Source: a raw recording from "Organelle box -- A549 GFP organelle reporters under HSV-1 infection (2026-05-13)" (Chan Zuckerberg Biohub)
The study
Live A549 human lung adenocarcinoma cells, each well carrying one GFP-tagged organelle marker, are filmed uninfected or infected with mCherry-tagged herpes simplex virus 1 (HSV-1) at MOI 3, on a spinning-disk confocal.

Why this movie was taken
It is one field of the uninfected control (well D4, 9 fields) for the EEA1 marker; the infected counterpart is well C4 (16 fields). The collection allows an organelle to be compared with and without infection. Top left: GFP-tagged EEA1, marking early endosomes (maximum projection, which may not span the cells' whole depth). Top right: label-free phase, reconstructed from brightfield, one plane. Bottom left: the virus's mCherry channel, one plane; no virus was added to this well. Bottom right: Hoechst (DNA), one plane. There are 8 frames, 3 h apart, at 0 to 21 h after virus was added to the infected wells; 0.352 µm per pixel. Cells can move, divide or detach unseen between frames. Fluorescence is shown with gamma 0.7 and fixed contrast, and the brightest parts can saturate. Bleaching, drift and focus are uncorrected. Fields of one well may overlap and are not independent replicates.

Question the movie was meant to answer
Without virus, how do EEA1-marked endosomes, cells and nuclei look over 21 h, and does anything change?

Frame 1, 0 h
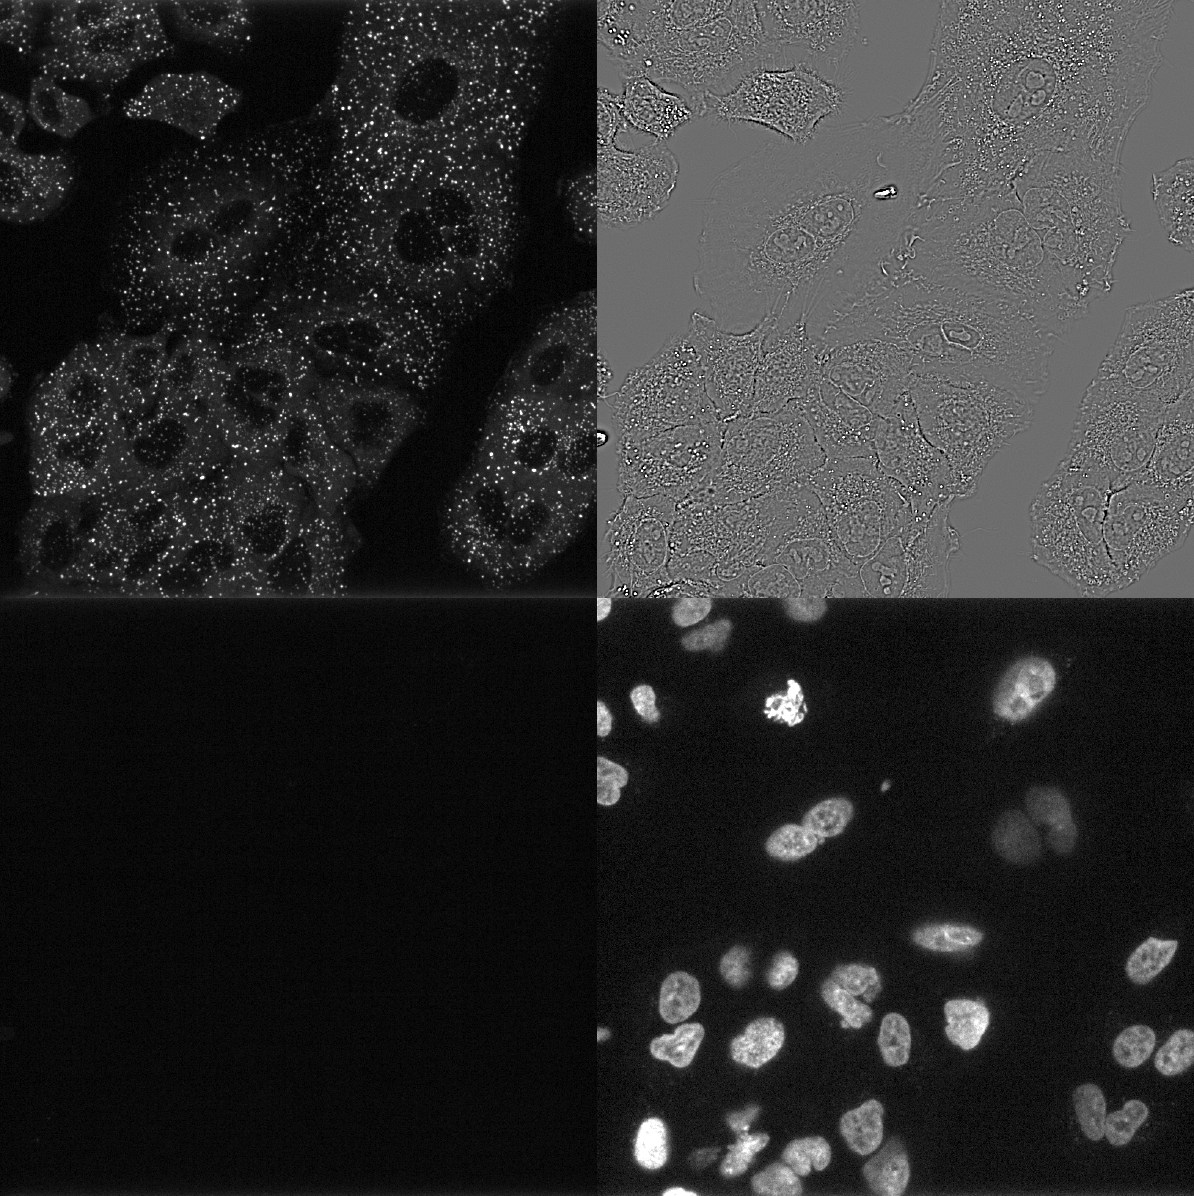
These A549 lung carcinoma cells carry GFP-EEA1, a tether that binds Rab5 and the lipid PI3P on early endosomes and helps incoming vesicles dock and fuse. Endocytosed cargo is sorted there, to be recycled or sent on toward lysosomes. Because EEA1 cycles between membrane and cytosol, both the puncta and the haze between them carry information. HSV-1 can enter some cells by endocytosis and later relies on host membranes for envelopment, so this virus-free well sets the baseline for what endosomes do on their own over 21 h.

At 0 h the endosomes are numerous, small and separate, scattered through the cytoplasm to the cell margins over a faint cytosolic pool that leaves interphase nuclei dark. Marker level and puncta density differ between cells, probably through expression and cell thickness. The population is mixed: compact epithelial islands lie beside very large, thin cells, one apparently binucleate. The culture is cycling: one cell near the upper-left group has condensed, thread-like chromatin, and its EEA1 haze shows no dark nucleus, suggesting early mitosis with the nuclear envelope already open, although the cell has not fully rounded. Its endosomes remain punctate. The mCherry channel is essentially empty, as expected without virus.

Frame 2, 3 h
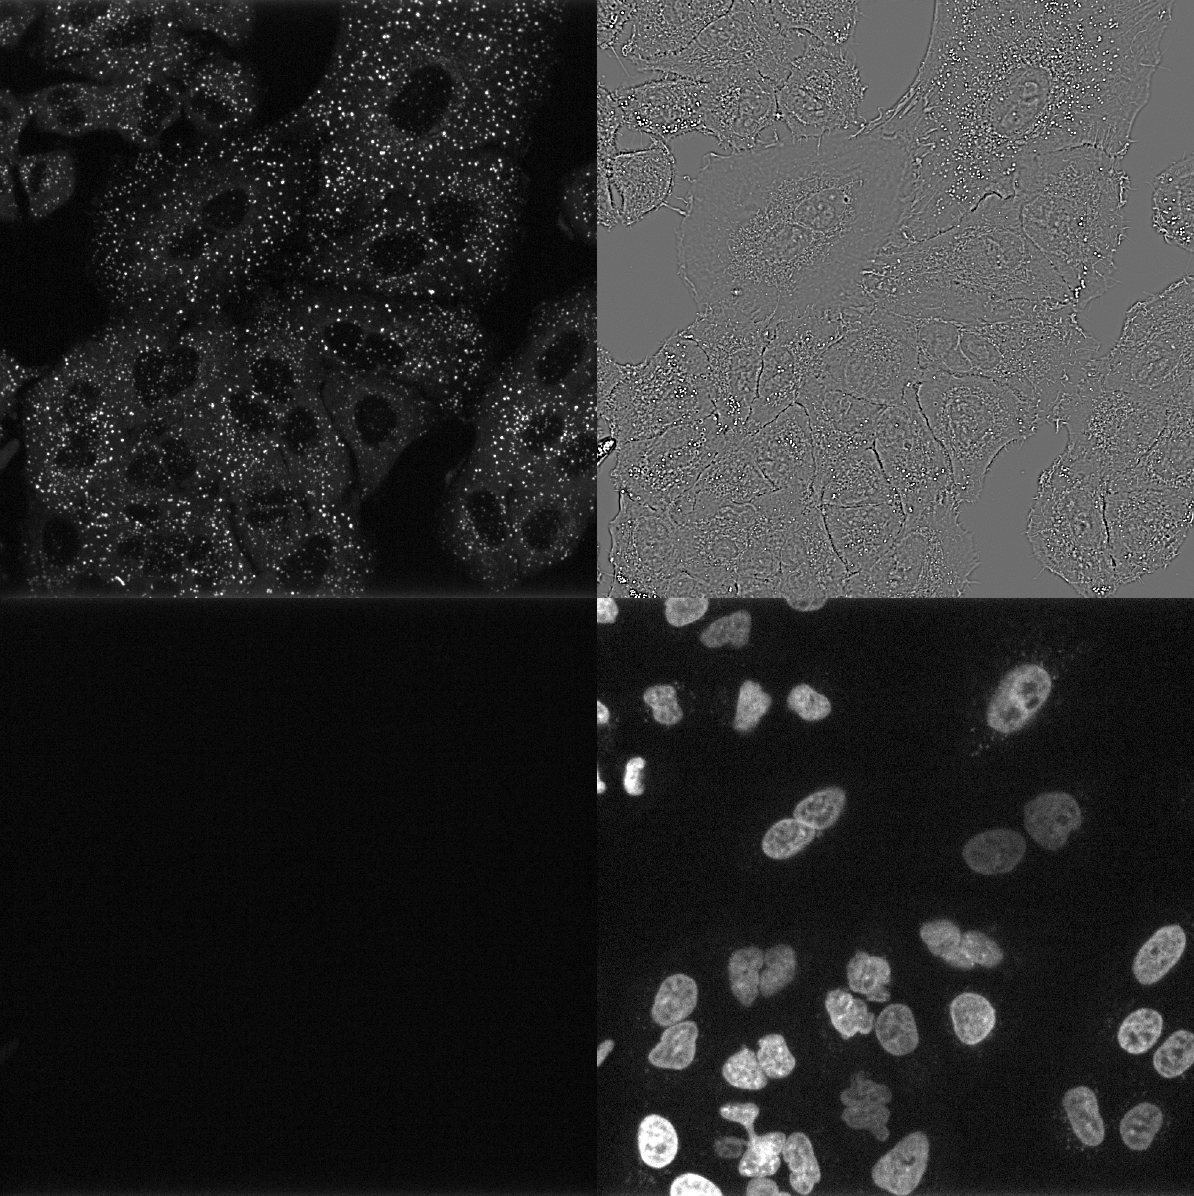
The condensed cell beside the upper-left island has finished mitosis: two smaller interphase nuclei now sit in its place. Both daughters have flattened back into the sheet, and EEA1 is again excluded from their re-formed nuclei, which supports the earlier reading of an open envelope. Each daughter carries scattered puncta, so early endosomes were shared between them, as expected for a dispersed organelle. It was not the only division: in the middle of the lower island, a large nucleus with coarsely granular chromatin at 0 h has given way to two bright, touching nuclei with a cell border between them. At the left edge, a bright, compact, bar-shaped nucleus lies across a narrow cleft from another, probably a pair completing cytokinesis.

Elsewhere the endosomes stay small, separate and widely spread, without evident clustering or enlargement. The large cell keeps its two touching nuclei, strengthening the binucleate reading. Cells have spread into some gaps, from about 82% to 88% of the field. The very large upper cell shows more distinct refractile granules, possibly lipid droplets or vesicles, and faint Hoechst specks beside its nucleus; sharper focus could contribute to both. mCherry remains essentially empty.

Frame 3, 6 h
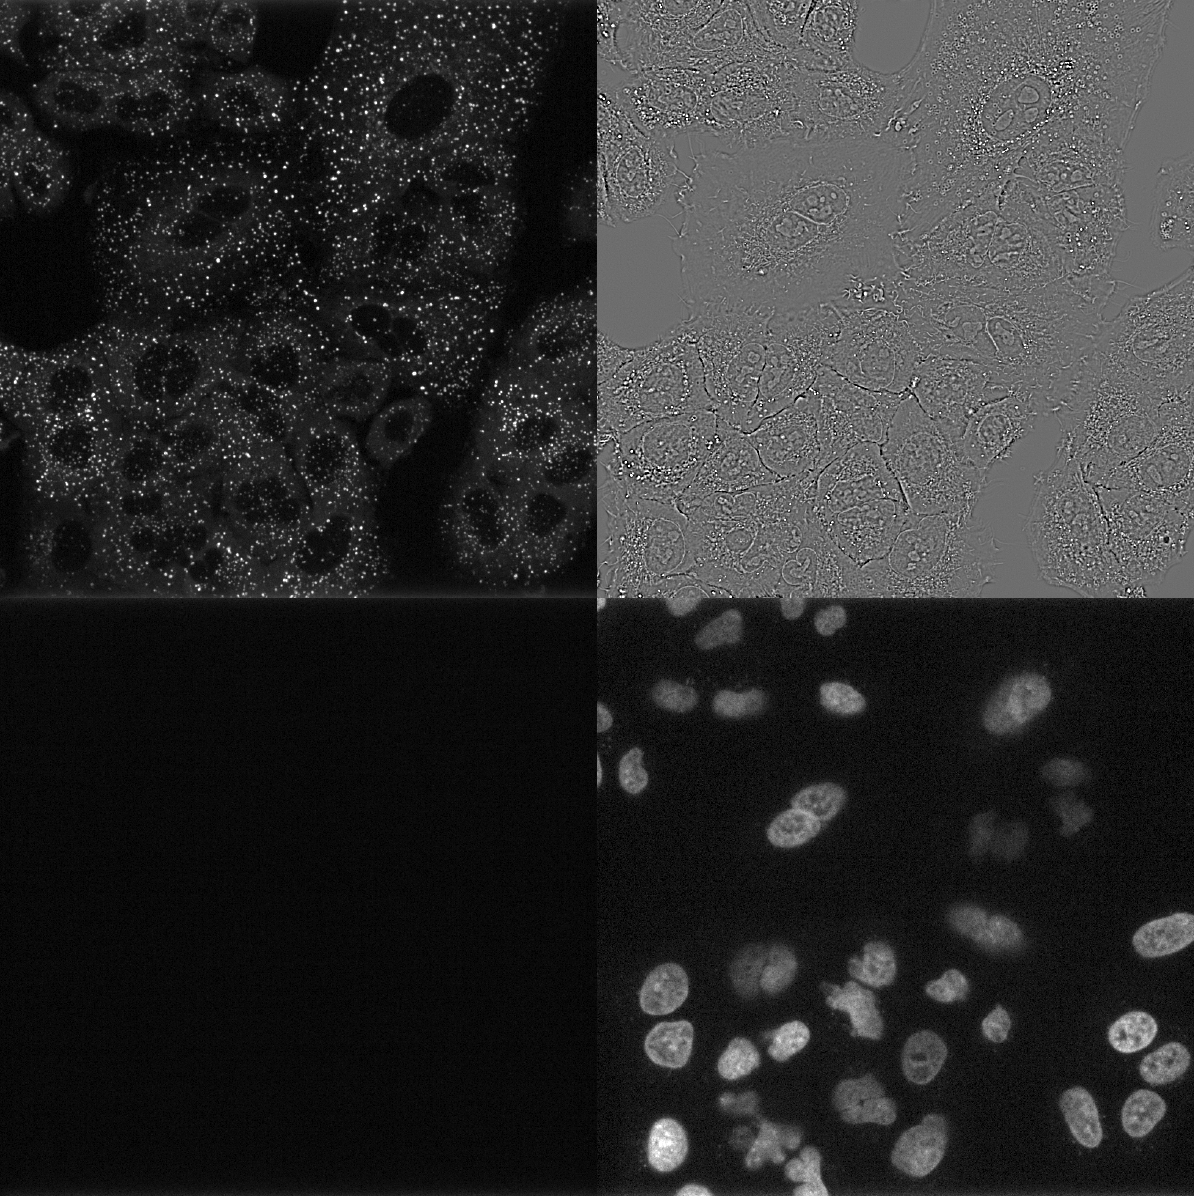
The culture keeps proliferating while its endosomes hold their scattered distribution. The low-EEA1 cell at the lower island's right margin has apparently divided: its single round nucleus is replaced by two small ones in two compact cells. Both have the parent's weak EEA1 haze and few bright puncta, consistent with daughters inheriting marker and endosomes. Below the very large upper cell, two neighbouring cells with one rounded nucleus each now hold four smaller nuclei. Phase contrast outlines each with its own nucleoli, so both cells probably went through mitosis rather than folding their nuclei; whether cytokinesis was completed is not clear. At the upper edge, one nucleus has become two with a border between them, probably another division. The bright bar-shaped nucleus near the left edge has returned to interphase texture and its cell has flattened, supporting late cytokinesis at 3 h.

Elsewhere the puncta stay small and separate, without sustained clustering or swelling, so division and spreading proceed without visible endosome collapse. The large upper cell's granules are less distinct and its Hoechst specks have faded from view as its nucleus blurs, so their earlier prominence may have been partly focus. mCherry remains empty.

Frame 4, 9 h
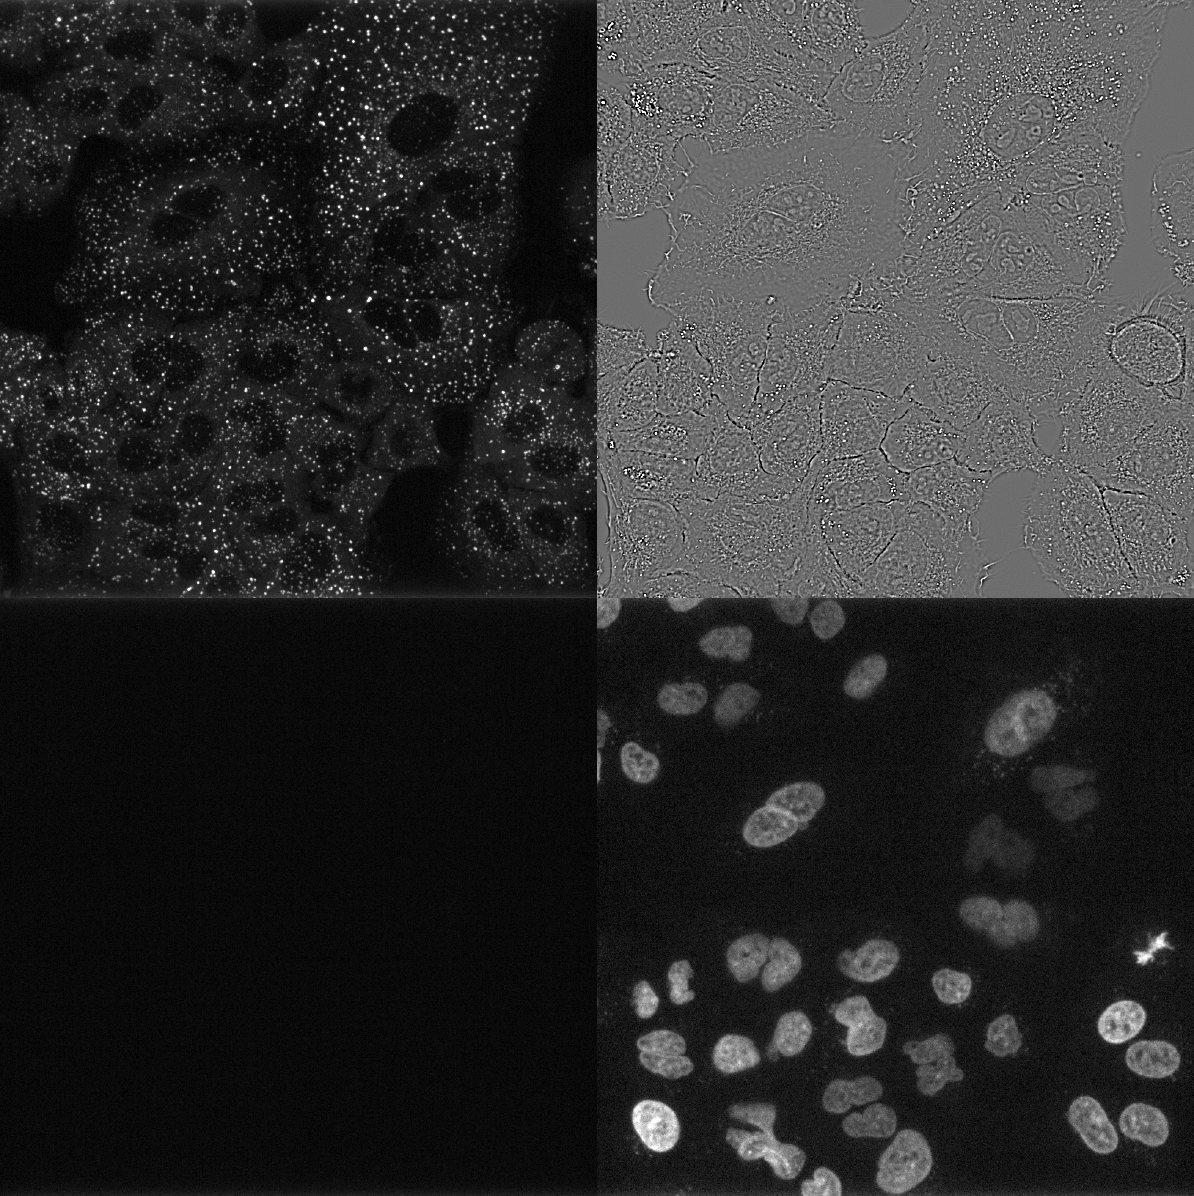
The culture is still cycling. A cell on the right-hand island, with an interphase nucleus at 6 h, has rounded up, and its chromosomes are condensed into a compact, intensely Hoechst-bright figure. Its projecting arms suggest prometaphase or metaphase, perhaps with a multipolar spindle, though one frame cannot settle that. Its EEA1 haze shows no clear nuclear void, while endosomal puncta persist. At the lower island's left margin, two large round nuclei have been replaced by two pairs of smaller ones, so both cells probably divided.

Under the large upper cell, the dim nuclei are still two touching pairs, each nucleus separately outlined and with its own nucleoli in phase. That supports the 6 h mitoses over lobed nuclei, although closely apposed pairs could also be binucleate cells left by failed cytokinesis. The large cell's granules are distinct again, and with its nucleus sharper the faint Hoechst specks around it have reappeared; the specks could be mitochondrial DNA or dye trapped in lysosomes. Sparser specks lie in other cells too.

Spreading cells narrow the gaps. Across the interphase cells EEA1 endosomes stay small and dispersed, and mCherry stays essentially empty.

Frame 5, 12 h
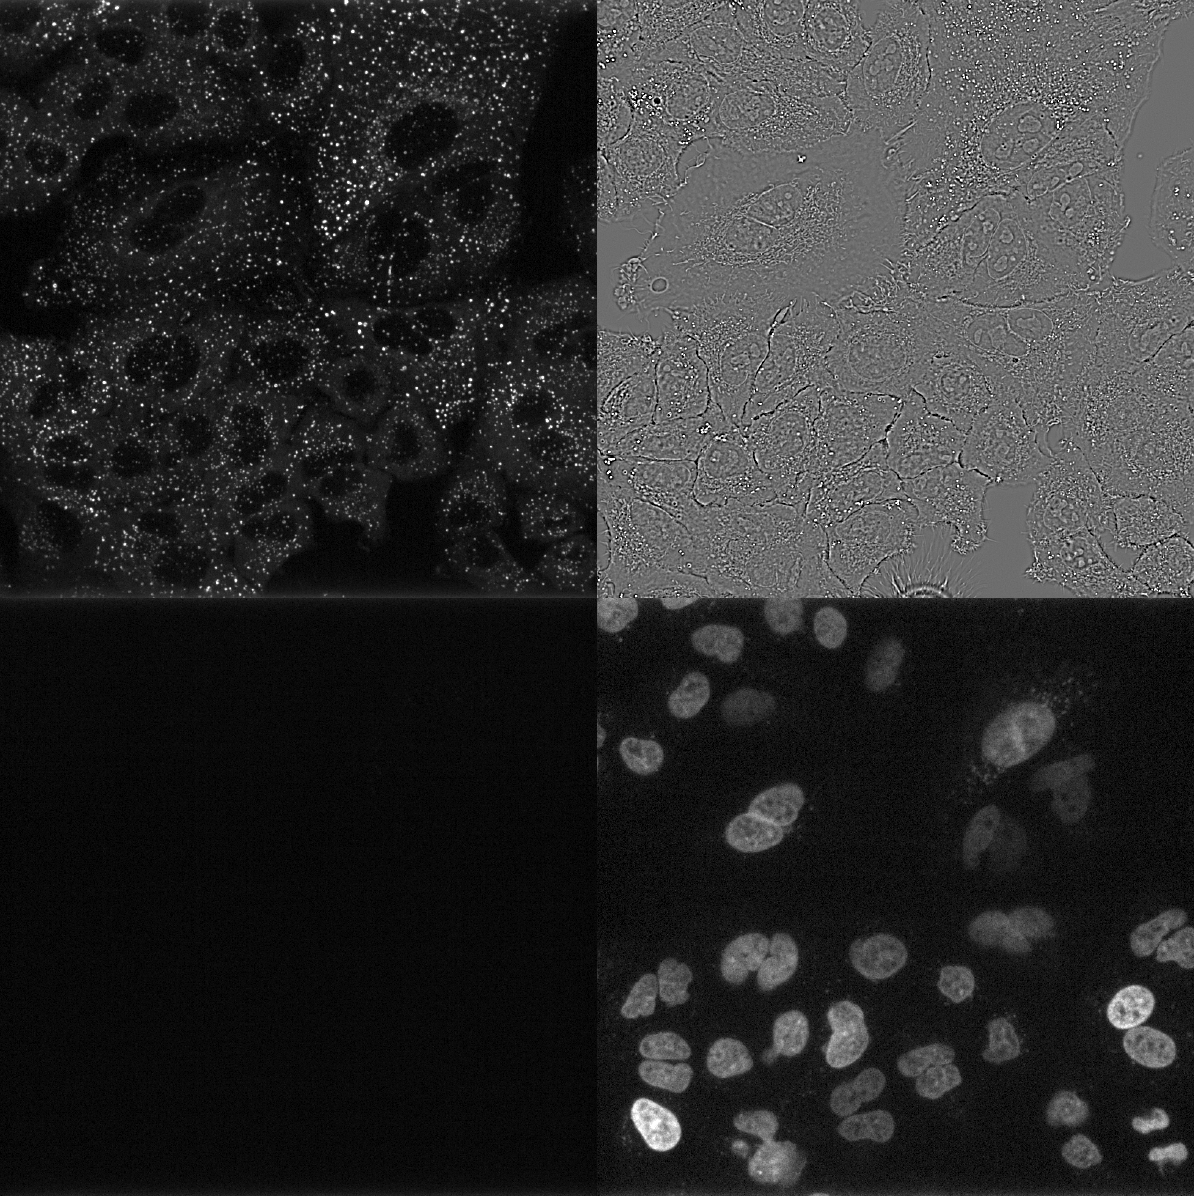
The culture is still dividing, and its endosomes are passed on without a lasting change in form. The rounded mitotic cell on the right-hand island has flattened, and two irregular nuclei, each a clear gap in the EEA1 haze, sit near its place. This supports a completed bipolar division, although the field edge could hide a third daughter. In the lower right, two nuclei have become four smaller ones. The bright, compact, misshapen pair has probably left mitosis most recently, and all four cells carry dispersed puncta. At the bottom edge, the cell with the large nucleus has pulled out of the sheet, and a rounded cell now sits there. It is probably entering mitosis, but its chromatin is not visible, so detachment or death remains possible.

The large binucleate cell has pushed a ruffling, puncta-bearing process about 12 µm into the gap on its left. Behind the ruffles lies a round vacuole about 6 µm across, dark for EEA1, with a bright EEA1 spot beside it; it is probably a macropinosome.

The dim nuclei below the very large upper cell remain four separately outlined nuclei in two pairs. The upper cell's perinuclear Hoechst specks persist although its nucleus has softened, so focus alone is a weaker explanation. Across the culture EEA1 puncta stay small and dispersed; mCherry shows only very faint specks around that nucleus.

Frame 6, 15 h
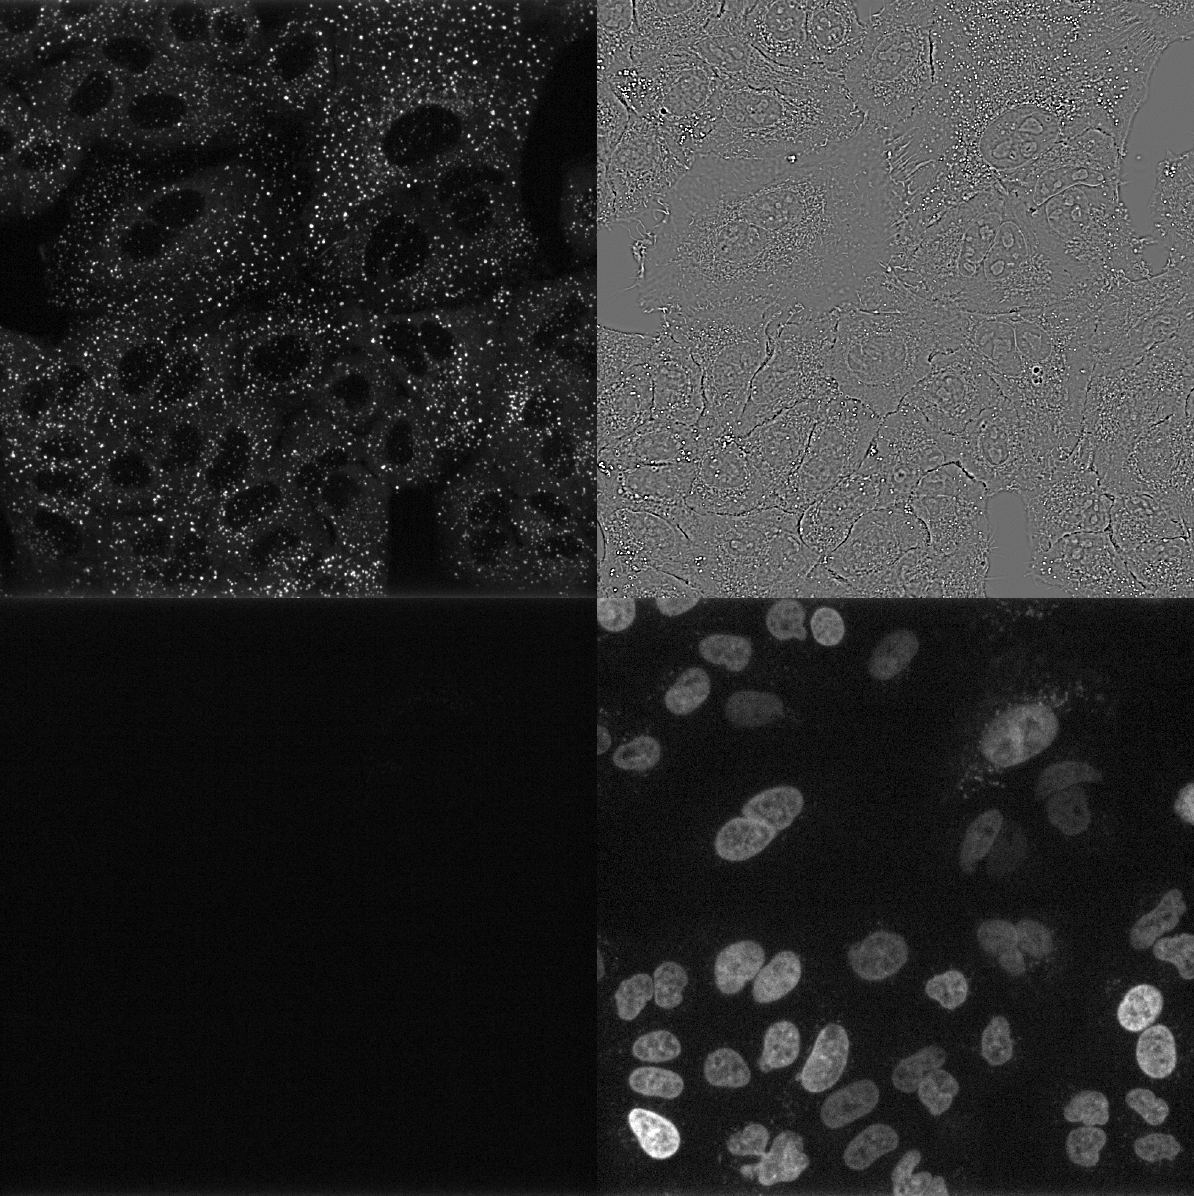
The culture is finishing its recent divisions, with no new mitotic figure in view. At the bottom edge, the rounded cell has flattened into the gap, and a cluster of irregular interphase chromatin is now visible there. This argues against death or detachment and fits mitotic exit, though the edge hides whether there is one lobed nucleus or two daughters. Bright EEA1 puncta spread through the reoccupied area, so its endosomes remain discrete. In the lower right, the compact, misshapen pair has expanded into ordinary nuclei, as expected when chromatin decondenses in early G1.

The large binucleate cell's left process has drawn back by roughly 7 µm, giving up part of its earlier advance, and the large vacuole behind it is no longer visible. The margin still ruffles, so this looks like a protrusion that advanced and partly withdrew; its nuclei stay paired. In the very large upper cell, faint Hoechst specks now also appear well away from the nucleus, with very faint mCherry-channel signal around the nucleus. With no virus present, this probably favours dye-loaded or autofluorescent granules. Its EEA1 puncta remain more crowded beside the nucleus than farther out, as at 12 h. EEA1 otherwise stays punctate and dispersed.

